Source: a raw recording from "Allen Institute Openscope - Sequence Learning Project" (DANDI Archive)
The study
Head-fixed mice on a running wheel passively watch three 2 s greyscale natural movie clips (A, B, C) while two-photon microscopy images four visual cortical areas at two depths each. It asks whether cortical neurons come to predict a learned sequence, and whether this is common to several areas.

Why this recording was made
It is one of many, from a session with clips and grey screen in random order and no earlier A-B-C training on record. Awake male mouse 686381, 118 days old, Cux2-CreERT2;Camk2a-tTA;Ai93; posteromedial visual cortex (PM), 285 µm deep, 15 min into the session. GCaMP6f in upper-layer excitatory neurons brightens when a cell fires. Left: fluorescence. Right: same field as dF/F against each pixel's median in this clip, 0% black to +33% white; flickering speckle is noise. 142 frames over 59.32 s, about 0.42 s apart, each averaging 4 raw frames, so brief events are blurred; smoothed, cropped, 1.19 µm per pixel (panel about 380 µm wide). Motion-corrected by the authors. Stimuli change every 2 s from 0.8 s; grey at 10.8, 16.8-26.8, 44.8, 50.8, 54.8 and 58.8 s, otherwise clips. Running speed (3 s means) ranges from 0 to 26 cm/s: mostly slow from 6 to 30 s, faster afterwards. The excerpt was not chosen for content and may be uneventful.

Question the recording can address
Does fluorescence in this field change during the clip, where and when, and does any change relate to the clips, the grey screen or running?

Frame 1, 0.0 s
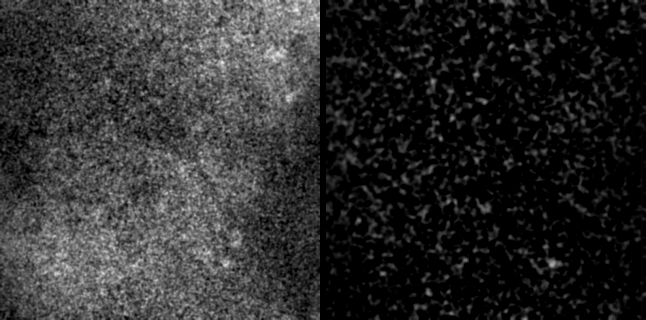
Excitatory neurons of upper-layer PM, a higher visual area that receives input from primary visual cortex and other sources, are being watched in an awake mouse that is running at about 14 cm/s. When one of these pyramidal cells fires, calcium enters through voltage-gated channels and binds GCaMP6f, which brightens within tens to hundreds of milliseconds and fades over several hundred more, so fluorescence reports recent spiking rather than single spikes. In this mouse line most isolated spikes go undetected under population imaging (PMC8060029), so a dark cell is not necessarily silent. At 285 µm, somata sit within a dense neuropil of labelled dendrites and axons, which probably supplies much of the diffuse, uneven glow here. In other mouse recordings, running goes with higher activity in some visual cells and lower in others, and in PM the average tends to fall (PMC8967903). With clips and grey shown in random order and no recorded A-B-C training, this session can probe responses to clips, to grey or to locomotion, but not a learned sequence.

At the start, with a clip on screen, the population looks mostly quiet: only a few soma-sized spots stand above the neuropil, and dF/F is largely speckle. One of the spots, in the brighter neuropil beside a similar spot, also exceeds its own median in dF/F by about a fifth, so that cell was probably firing recently. A single frame cannot tie this to the clip.

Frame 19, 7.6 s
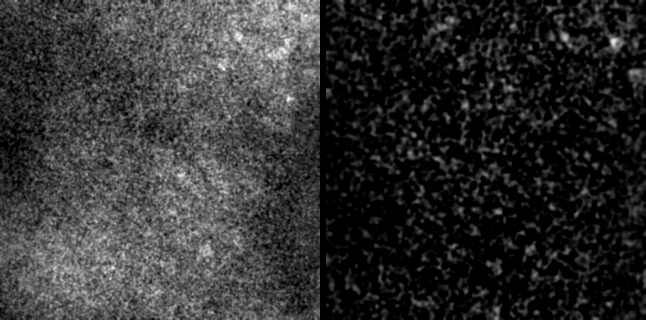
Single PM neurons fire in turn, while the population as a whole stays sparse. The clearest is a cell in the bright neuropil that is quiet until the clip starts at 0.8 s, strongly lit from 1.3 s through the rest of the clip, and back to baseline by 3.4 s. GCaMP6f should fade largely within a second, so one spike burst would hardly keep it this bright; the cell probably spiked repeatedly or in separate bursts. Its activity begins about 0.5 s into the 0.8-2.8 s clip, as a visual response would, but one presentation cannot exclude spontaneous firing. A second cell, at the field edge, is active over much the same time and briefly again at 3.4 s, and a third flashes at 2.9-3.4 s.

At 5.0 s a different cell lights up, about 24 µm from the one active at 0.0 s, and it has faded by 6.3 s. The clip had changed only 0.2 s before, so its spikes may have begun under the previous one. By 7.6 s, 0.8 s into another clip, two cells about 60 µm apart brighten in the opposite corner's neuropil. The mouse runs throughout (14-18 cm/s at first, slower from 6 s), yet these events are scattered, which argues against a shared clip-onset or running signal so far.

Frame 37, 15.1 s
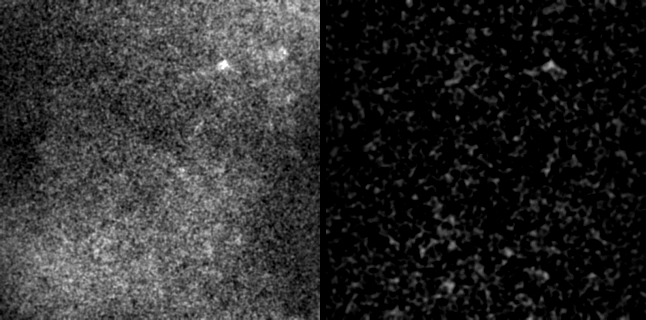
PM stays sparse, with individual pyramidal cells taking brief turns. The two cells lit in the bright corner neuropil at 7.6 s, about 60 µm apart, stay strong through 8.8 s and are both at baseline by 9.7 s. They rise and fall together across almost the whole clip, which fits shared visual drive or common input, though coincidence remains possible.

A cell in the opposite neuropil is active from 10.1 s, before grey begins at 10.8 s, and its signal persists to 11.8 s. With GCaMP6f's decay, it probably spiked again after the clip ended. Other cells light up between 11.4 and 12.6 s, so grey does not silence the area; these could be offset responses or spontaneous firing. From 13.0 to 13.9 s, in the next clip, no cell stands out clearly.

At 14.3 s a cell with a bright baseline brightens further, late in that clip, and its signal is already shrinking at 15.1 s. Firing therefore began before the 14.8 s clip change and cannot be a response to it. The same cell had brightened briefly at 10.9 s. By now the mouse has stopped running.

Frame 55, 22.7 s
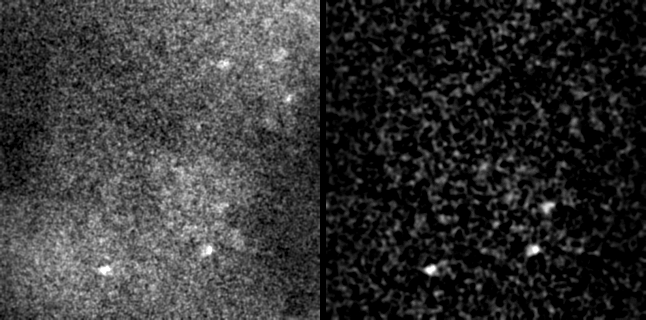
PM pyramidal cells fall quiet while the mouse stands still, then fire again with no clip on screen as it starts to move. The bright-baseline cell is back near its median by about 16 s, and almost no cell stands out from 16 to 20 s, spanning the switch to grey at 16.8 s. This gives no sign of a strong clip-offset response here, although running is also near zero from 12 to 21 s.

Activity returns 4 s into grey. At 21.0 s the cell that had fired through the 0.8 s clip lights up abruptly and stays lit through 22.7 s, suggesting sustained or repeated spiking. It therefore does not need a clip. A cell about 120 µm away, hinted at from 20.6 s, grows strong by 22.7 s; it had also brightened in the earlier grey, around 12 s. Another joins at 22.7 s, about 50 µm from that one, and a cell at the opposite field edge is lit from 21.0 to 22.3 s.

With no clip for 4-6 s, this firing is probably driven by internal or motor-related input. The mean speed for 21-24 s is 8 cm/s against about 1 cm/s just before, so movement or the arousal that accompanies it is a good candidate. The slightly higher diffuse dF/F from 20.2 s could be neuropil activity of the same origin, or a small focus shift.

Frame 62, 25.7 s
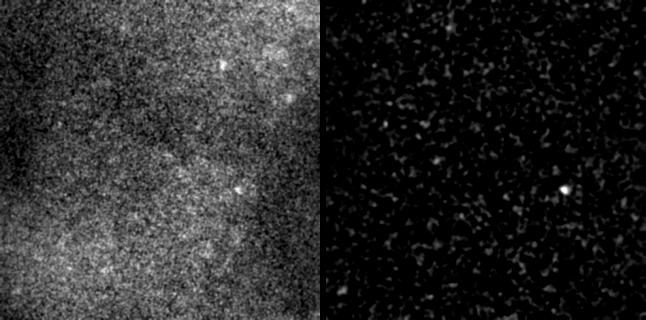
PM firing passes from one set of pyramidal cells to another while the screen stays grey. The cell lit at 21.0-22.7 s fades to a remnant by 23.1 s, and the cell that joined last declines more slowly, still weakly present at 24.0 s. The longer-active cell stays raised until 24.0 s and has largely faded at 24.4 s; its small dip at 23.1 s is within noise.

A cell at the opposite field edge lights up at 23.6 s and is fading at 24.0 s; it is the edge cell that fired during the first clips. Then a neuron about 30 µm from the cell that joined last becomes the field's strongest signal: rising from 24.0 s, peaking at 24.4-25.2 s, and smaller but still clear at 25.7 s. Its climb over three samples suggests a burst or repeated spikes, followed by calcium clearance. A weaker corner signal rises and falls over a similar period.

The same cells firing in clips and in grey shows that stimulus alone does not set their activity. A modest running bout falls in 21-24 s and speed drops again to about 2 cm/s, while diffuse dF/F peaks at 23.6 s and is back at baseline by 25.2 s. Movement-related or other internally generated drive is therefore the likeliest source, though one bout cannot prove it.

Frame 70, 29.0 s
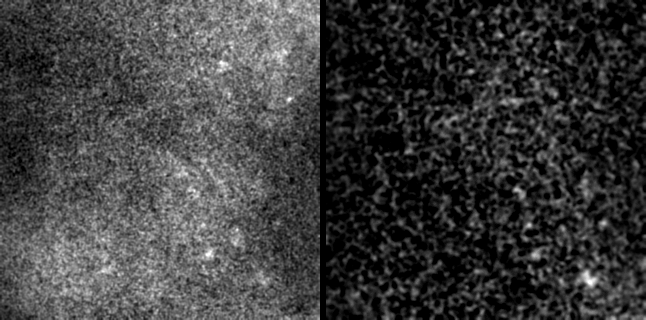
PM pyramidal cells fall largely quiet, then a different neuron fires near the end of the first clip after the long grey. The strong cell of 24.4-25.2 s has dropped to a weak signal by 26.1 s and lingers at about that level through 26.9 s, so a few new spikes probably topped up its clearing calcium; a brief focus shift could have exaggerated the drop. A cell about 90 µm away lights up only at 26.9 s, just 0.1 s after a clip returns, and no soma stands out convincingly at 27.3-28.2 s. The return of a clip therefore recruits almost no detectable cells, with the mouse nearly still.

By 28.6 s a neuron about 115 µm from the earlier strong cell is active, 1.8 s into this clip, and it remains clear at 29.0 s as the next clip begins. A late scene could have driven it, but so could spontaneous firing. Diffuse dF/F starts rising by 28.6 s and is 2-8% higher in every part of the field at 29.0 s, 0.2 s into the new clip, with several weak spots. Such a uniform rise fits neuropil activation by the clip or by arousal; bright resting somata do not dim together, so a focus shift is possible but not clearly shown.

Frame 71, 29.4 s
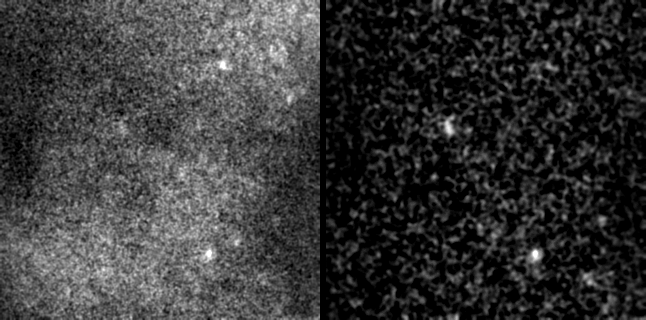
Two other pyramidal cells take over the firing as the neuron active at 28.6-29.0 s falls back, leaving only a faint remnant that fits GCaMP6f decay after its spiking stopped. About 70 µm away, a cell with a bright baseline reaches strong dF/F, and another about 180 µm from that one lights up where no signal stood out before. This sample is 0.6 s into the clip that followed directly on another at 28.8 s. The bright-baseline cell had already begun to rise at 28.6 s, so the new clip cannot have started its firing, though it may have added to it. The second cell appears only now, so a visual response is possible; spontaneous firing is equally possible on one presentation.

The field-wide rise is subsiding but not over, with most regions still about 1-4% above their medians. A faint line and a ring-shaped soma visible at 29.0 s are no longer distinct, which hints at a small focus shift. Bright resting somata keep their contrast as a group, however, so the shift, if real, is too small to explain the two compact signals, and neuropil activation with the clip or arousal remains open.

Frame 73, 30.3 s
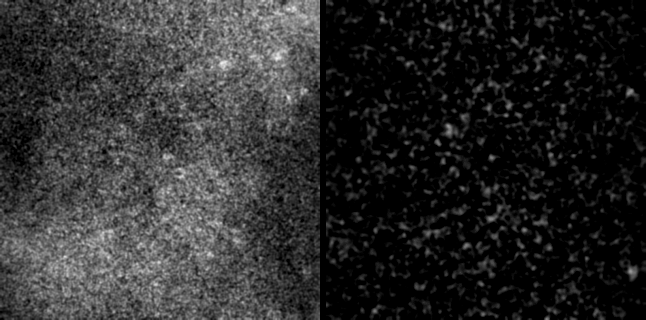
PM's brief firing subsides while the clip stays on screen. The bright-baseline cell drops sharply by 29.9 s and shows no dF/F signal at 30.3 s. The cell about 180 µm from it fades more slowly, still clear at 29.9 s and faint at 30.3 s, as expected if GCaMP6f is releasing calcium after one burst, perhaps with a few later spikes. A third neuron, beside the bright corner neuropil and about 220 µm from both, lights up at 29.9 s, about 1.1 s into the clip, and is weaker at 30.3 s, when another weak signal appears farther along the same field edge.

These staggered turns do not look like one shared clip-onset response; different scenes could recruit cells in sequence, or they could fire spontaneously. The bright-baseline soma has simply returned to its resting brightness at 30.3 s, and the other bright somata keep theirs as a group, so the fade probably reflects calcium clearing rather than a loss of focus. Diffuse dF/F has also fallen back slightly below its median. With most of its spikes undetectable at this depth and resolution, the quiet is not evidence of active suppression.

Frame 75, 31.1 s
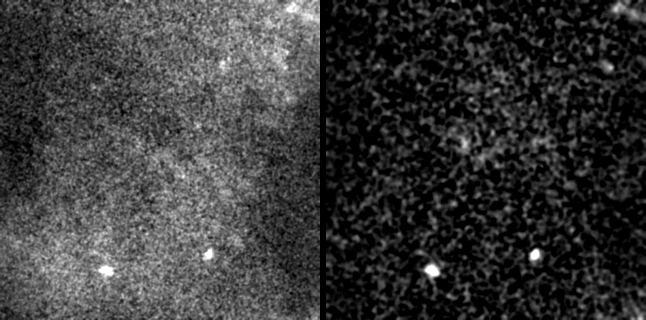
Two pyramidal cells about 120 µm apart switch from no detectable signal at 30.7 s to PM's strongest dF/F by 31.1 s. Both have fired before: one in the first clip and again in grey at 21.0-22.7 s, the other, with the bright baseline, at 29.4 s. Both are soma-sized and outshine the surrounding neuropil, so each probably fired a burst that loaded GCaMP6f with calcium. A faint curved extension beside one may be calcium in a dendrite, though noise could mimic it. A new clip began at 30.8 s, about 0.3 s earlier, so this near-simultaneous onset fits shared visual drive better than the staggered events after 28.8 s. One presentation cannot separate that from faster running, which begins around now, or from coincidence.

Weaker signals also appear in the bright corner neuropil, while the weak edge signal of 30.3 s lasts through 30.7 s and then disappears. Diffuse dF/F rises again across the whole field, as it did 0.2 s after the previous clip change. A brief neuropil response to the new clip, arousal or slight tissue motion could each produce it; the resting somata that are not firing show no common change in contrast, so refocusing is unlikely to have created the two cells' onset.

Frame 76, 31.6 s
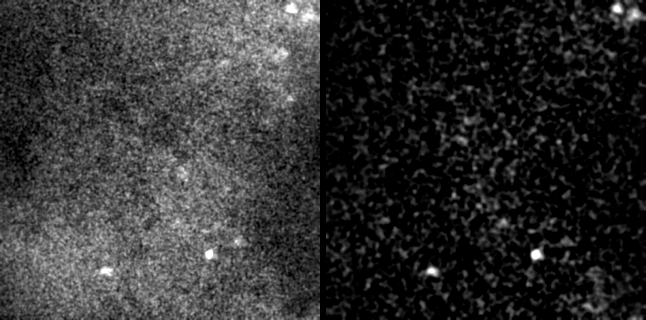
PM's two strongly active pyramidal cells now diverge. One stays as bright or slightly brighter, so it probably kept spiking, while its partner about 120 µm away shrinks and dims by roughly a quarter, as expected if its burst ended and GCaMP6f is releasing calcium. Both signals outlast the field-wide rise, which falls from about 3% to under 1% within this one sample. That makes real firing a firmer explanation than neuropil or refocusing for their appearance at 31.1 s. The faint extension beside the dimming cell is no longer distinct, leaving dendritic calcium unconfirmed.

In the bright corner neuropil, about 300 µm away, the weak signals become two distinct soma-sized spots roughly 20 µm apart. These neighbours probably fired too. With the clip about 0.8 s old, several cells active together fits visual drive, but faster running or chance could also explain it.

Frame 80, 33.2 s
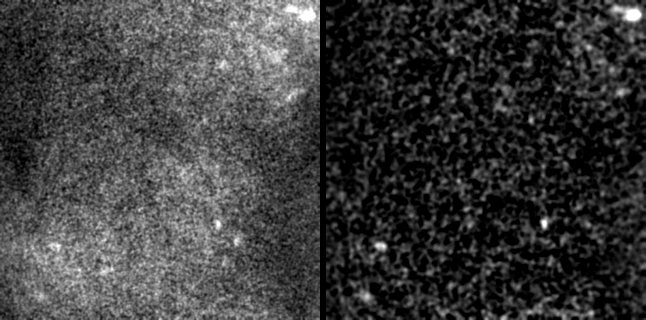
Firing in PM passes to new pyramidal cells within a single clip, while one corner neuron stays active. The strongest cell at 31.6 s and its partner decline over the next two samples, as calcium clears once spiking stops. A neuron about 40 µm from the former appears at 32.0 s, 1.2 s into the clip, along with a weaker neighbour, already visible at rest, about 30 µm farther on. Both hold through 32.8 s; at 33.2 s the first is smaller and its neighbour has largely faded, so repeated spiking followed by calcium clearance fits.

In the bright corner, one of the neighbouring cells strengthens by 32.0 s and remains intense at 33.2 s, longer than one brief burst should last. Its partner dims, then weakly recovers.

Another cell, about 190 µm from the first new one, lights up at 32.8 s, too close to the clip change to attribute to it. Different scenes within a clip could recruit successive cells, but faster running or spontaneous activity remain alternatives.

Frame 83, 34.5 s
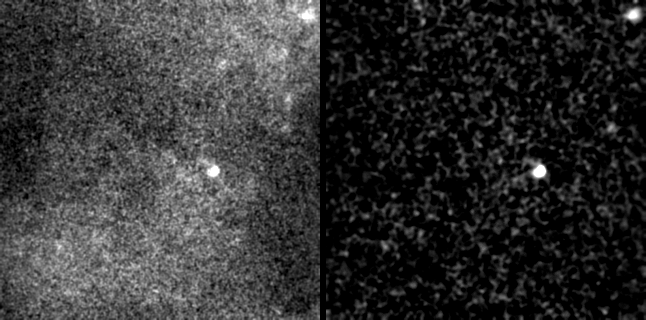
A new pyramidal cell near the field centre becomes PM's strongest signal while much of the earlier activity subsides. It is undetectable at 33.2 s, clear at 33.7 s, and intense at 34.1 and 34.5 s, a stepwise rise suggesting a burst or continued spiking that kept loading GCaMP6f with calcium. A faint extension beside the soma may be a calcium-filled proximal dendrite, though adjacent neuropil could look similar. Its onset, roughly 0.4-0.9 s after the 32.8 s clip change, could reflect a scene within the clip, but fast running or spontaneous firing remain possible.

The nearby cell, about 60 µm away, is near baseline by 33.7 s, and the cell lit at 32.8 s stays visible through 33.7 s before fading by 34.5 s. The corner neuron has not weakened: it is as bright at 34.5 s as at any point since 32.0 s. After about 3 s of firing that spans a clip change, its activity is clearly not confined to one clip. A weak spot also appears above the centre at 34.5 s, 1.7 s into the clip.

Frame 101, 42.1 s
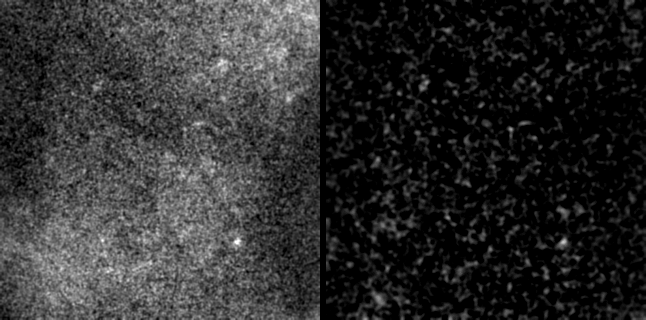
PM keeps passing firing between pyramidal cells until about 39 s, then settles into near-silence while clips keep changing. By 35.8 s the central and corner neurons are back near baseline, and a pyramidal cell about 150 µm from the central one is strongly active, 1.0 s into a clip; it is the cell that fired around the 10.8 s switch to grey. Only a weak signal remains there at 37.0 s, consistent with GCaMP6f releasing calcium, perhaps after a few late spikes.

Neurons at the field edge, below the bright corner, become active from 37.0 s and peak at 37.4 s; a neighbour roughly 25 µm away follows at 37.9 s, along with a separate cell on another edge that stays lit to about 39.5 s. Clustered turns like this could reflect shared input, or chance. At 38.3-38.7 s another cell brightens late in this clip B. It had shown a weaker signal at 34.5 s, at the same point of the previous B, so this looks like a response to a late scene.

No cell stands out strongly at 40-41.7 s, so clips and generally faster running do not ensure strong firing here. At 42.1 s a visible resting soma brightens modestly, 1.3 s into a clip.

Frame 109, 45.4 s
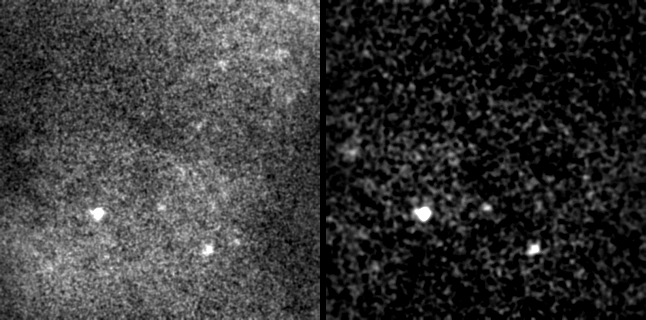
PM breaks its near-silence with a small group of pyramidal cells firing around the switch from clip to grey at 44.8 s. After only a weak spot at 42.5-42.9 s and no clear soma at 43.3-43.8 s, a cell at the field edge below the bright corner flashes at 44.2 s, late in the clip, and is faint by 45.0 s, as after a brief burst.

By 45.0 s another neuron is strongly lit, and its signal enlarges by 45.4 s, so it probably kept spiking; the same cell fired at 35.8 s, within a clip, so it is not specific to grey. A weaker cell about 75 µm away lights up with it. A third, about 135 µm from the strong one, is at baseline at 45.0 s and bright at 45.4 s, so it very likely began firing in grey. This is the cell that was active at 12 s and from 21.5 to 24 s, also in grey, so it may favour the blank screen. These onsets fit a clip-offset response, but late clip drive could explain the first pair, and fast running or spontaneous firing could explain all three. The 16.8 s switch, with the mouse still, brought no such burst. Diffuse dF/F also rises, from neuropil or focus, but cannot account for such compact signals.

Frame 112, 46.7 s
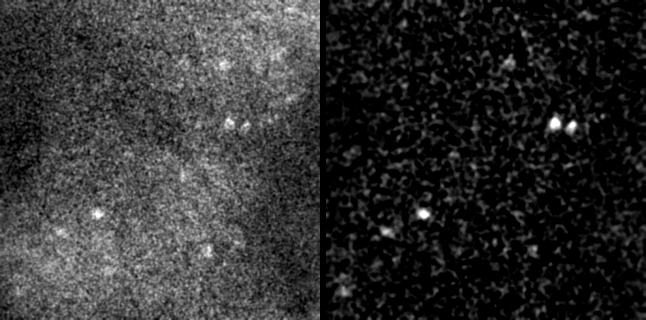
Two PM neurons about 20 µm apart begin firing late in grey as the cells that fired around its onset wind down. The stronger of the pair is barely hinted at by 45.9 s and clearly active by 46.3 s. Its neighbour is faint at 46.3 s and distinct by 46.7 s, so calcium rises in sequence or at different rates. These rises start roughly 1.1-1.5 s after the clip ended, so a prompt offset response is less likely than internally driven or running-related activity. Their proximity could reflect shared input, or chance.

The strong cell, about 190 µm away, shrinks gradually but remains clear at 46.7 s, about 1.7 s after it was first seen. That is long for GCaMP6f to clear one brief burst, so it probably spiked on into grey. The third cell fades by 46.7 s, as expected once spiking stops, and the weakest is gone by 45.9 s. A visible resting soma about 50 µm from the strong cell brightens modestly, but changing focus could contribute.

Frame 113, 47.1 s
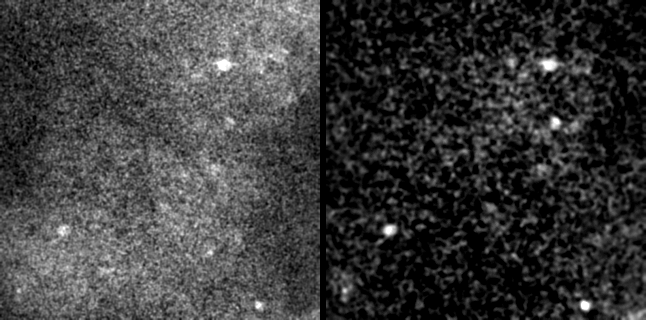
Three widely spaced pyramidal cells in PM are strongly active just after the screen switched from grey to a clip at 46.8 s, as the late-grey activity drops. One, beside the bright corner neuropil, goes from a resting soma with no dF/F signal to one of the field's largest. A second, near the opposite field edge about 290 µm away, appears from nothing. The third, the resting soma that had brightened modestly, strengthens.

At about 0.3 s into the clip, the first two onsets fit a shared visual onset response, though fast running or chance could also align them. The third cell was already rising in grey, so the clip cannot have started its activity.

The neighbouring pair declines, one cell to a faint remnant. The long-active strong cell falls to near baseline within 0.4 s, fast but within the range of other cells here once their spiking stops, so it probably ceased firing at about the clip onset. Diffuse dF/F rises across the field by more than 3%, as it did just after the 28.8 and 30.8 s clip changes; a brief neuropil response is plausible, with arousal or tissue motion as alternatives. Bright resting somata do not dim together, so a focus shift need not be invoked.

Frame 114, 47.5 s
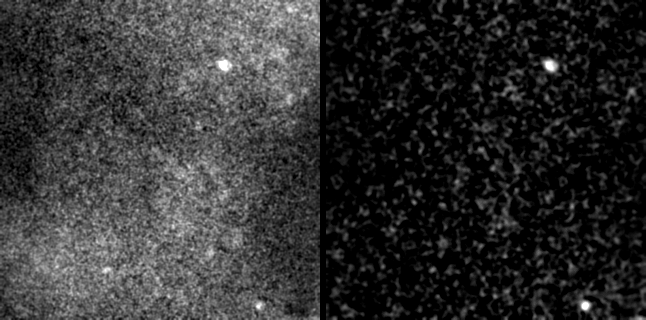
Two of PM's three active pyramidal cells stay strongly lit about 0.7 s into the clip, so they probably kept spiking, although GCaMP6f still clearing calcium from a large burst could sustain them for 0.4 s. The cell beside the bright corner neuropil and the one about 290 µm away, near the opposite edge, hold nearly unchanged dF/F while the field-wide rise around them collapses from more than 3% to under 1%. That makes real firing a firmer explanation than neuropil or refocusing for their paired onset, and shared clip drive remains plausible, as do fast running and chance.

The third cell and the remaining member of the late-grey pair fall back to near baseline together. Both had been active since the grey period, so their firing probably ended soon after the clip began. Their drops are steep for GCaMP6f but similar to others in this field, and the bright resting somata do not dim as a group, so a focus shift is possible without being needed. The corner cell also loses its sideways extensions and becomes compact, so these were more likely motion blur or out-of-plane processes than lasting dendritic calcium.

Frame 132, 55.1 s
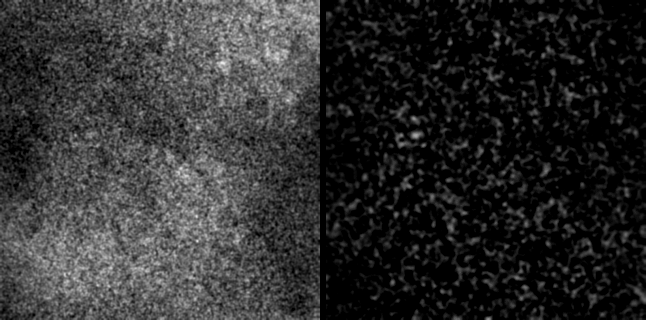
PM fires in two small groups tied loosely to clips, with one pyramidal cell dominating the grey between them. The edge cell of 47.5 s is near baseline by 48.4 s and its corner partner only by about 49.2 s, so the partner kept spiking longer. At 48.8 s, right at a clip change, the neuron that fired at 32.8 s lights up again. By 49.2 s, 0.4 s into the repeated clip A, the bright-baseline cell and the corner neuron join it, about 310 µm apart; both had also fired early in the clip A at 30.8 s. All three fade over the next second. This recurrence favours visual drive, though the clip A presentations at 38.8 and 40.8 s brought nothing similar.

A cell that had fired in the first clip, in long grey and at 31.1 s rises just as grey begins at 50.8 s. It stays intense to 53.0 s, and lingers at 53.4 s after a clip has returned, so it must have kept spiking for about 2 s.

That clip starts at 52.8 s, and by 53.4 s the edge cell active at 47.1-47.5 s is strong again, with a neighbour about 35 µm away and a distant edge cell. By 55.1 s, 0.3 s into grey, only a weak spot remains.

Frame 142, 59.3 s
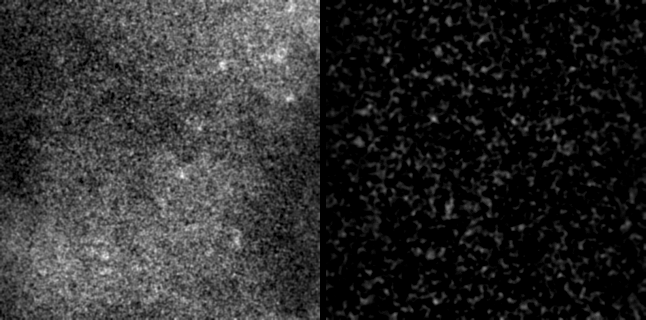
PM's pyramidal cells stay nearly silent through grey, then fire in brief turns once a clip returns at 56.8 s. No neuron fires strongly in these grey samples, which weakens a simple grey-linked account of the cell active at 50.9-53.4 s.

At 57.2 s, 0.4 s into the clip, one edge neuron is strongly active and a central soma weakly so. The edge neuron is the one that lit up at 47.1 and 53.0 s, so it has now fired within 0.5 s of the last three grey-to-clip switches, with three different clips. It stayed dark at the 12.8 s switch and near baseline at 26.8 s, when the mouse was nearly still. By 58.1 s another cell, about 200 µm away, is active.

At 58.5 s a third cell appears about 215 µm from that one, 1.7 s into clip B. It fired at the same late point of the B clips at 34.5 s (weakly) and 38.7 s, and hardly at other times, so a late scene of B probably drives it. Only the first B, at 6.8 s, brought no response. By 59.3 s, 0.5 s into grey, only a faint remnant of one cell survives.

Overall, firing was sparse in both clips and grey, but a few cells recurred at matching moments of the stimulus.

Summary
Upper-layer excitatory neurons in PM fire sparsely. Spikes admit calcium, GCaMP6f brightens, and the signal fades as calcium clears. Over this minute, small sets of pyramidal cells took turns while most detectable somata stayed near baseline, and several of the same cells fired repeatedly. Single cells fired at 0-15 s. After a quiet spell at about 16-20 s, with the mouse still, several fired in continuous grey from 21.0 to 25.7 s, beginning with a modest running bout. Two cells 120 µm apart became strong at 31.1 s, and a corner pair was distinct by 31.6 s; one of that pair stayed active until 34.5 s, across a clip change. A central cell peaked at 34.1-34.5 s. Near-silence at 40-43.8 s gave way to a group around the clip-to-grey switch at 44.8 s, a neighbouring pair by 46.7 s, three cells at 49.2 s, one dominant cell at 50.9-53.0 s, a group at 53.4 s and brief turns at 57.2-58.5 s. Small focus shifts are possible, but bright resting somata never clearly dimmed together.

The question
The movie answers this partly. Fluorescence clearly changes, in compact, soma-sized signals scattered across the field. Clips: one cell brightened 1.5-1.9 s into three of four clip B presentations (34.5, 38.7, 58.5 s) and hardly otherwise, more than expected by chance across the field, so a late scene of B probably drives it. An edge cell fired within 0.5 s of the last three grey-to-clip switches but not clearly at two earlier ones, when the mouse was nearly still. The bright-baseline cell was strong early in two of eight clip A presentations. Field-wide brightness was on average about 0.8% above its median just after clip onset and 0.7% below it late in clips, weak evidence for a brief neuropil response. Grey: clearly lit spots were about as frequent in grey as in clips, roughly one per sample. One cell's clear episodes (12, 21.5-24 and 45.4-46.7 s) all fell in grey, a pattern found after the fact. Running: the quietest stretch was at standstill, but 40-43.8 s was nearly silent at 20-25 cm/s, and firing did not track speed overall. Sequence learning cannot be tested here.

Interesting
First, two cells only about 7 µm apart in the image behaved differently: one was active in grey, the other most strongly early in clip A. They may be overlapping somata at different depths, and I am moderately sure they are distinct. Other neighbours about 20 µm apart were active together at 31.6 and 46.7 s, which may not exceed chance. A volume scan and responses over all repeats in the session would separate identity from preference.

Second, some cells stayed lit for about 2-3.5 s: the corner neuron at 31.1-34.5 s and the cell at 50.9-53.0 s. Continued spiking is likely, given GCaMP6f's decay, but its cause is unknown. Spike inference at full frame rate, or cell-attached recording, could distinguish sustained firing from slow clearance.

Third, strong firing began about 4 s into unbroken grey, together with a small running bout. Movement or arousal is plausible with moderate confidence, since in other recordings many visual neurons, in PM too, follow running in either direction (PMC8967903). Comparing these cells across bouts in grey, darkness and clips, with pupil and face video and focus tracking, would help.

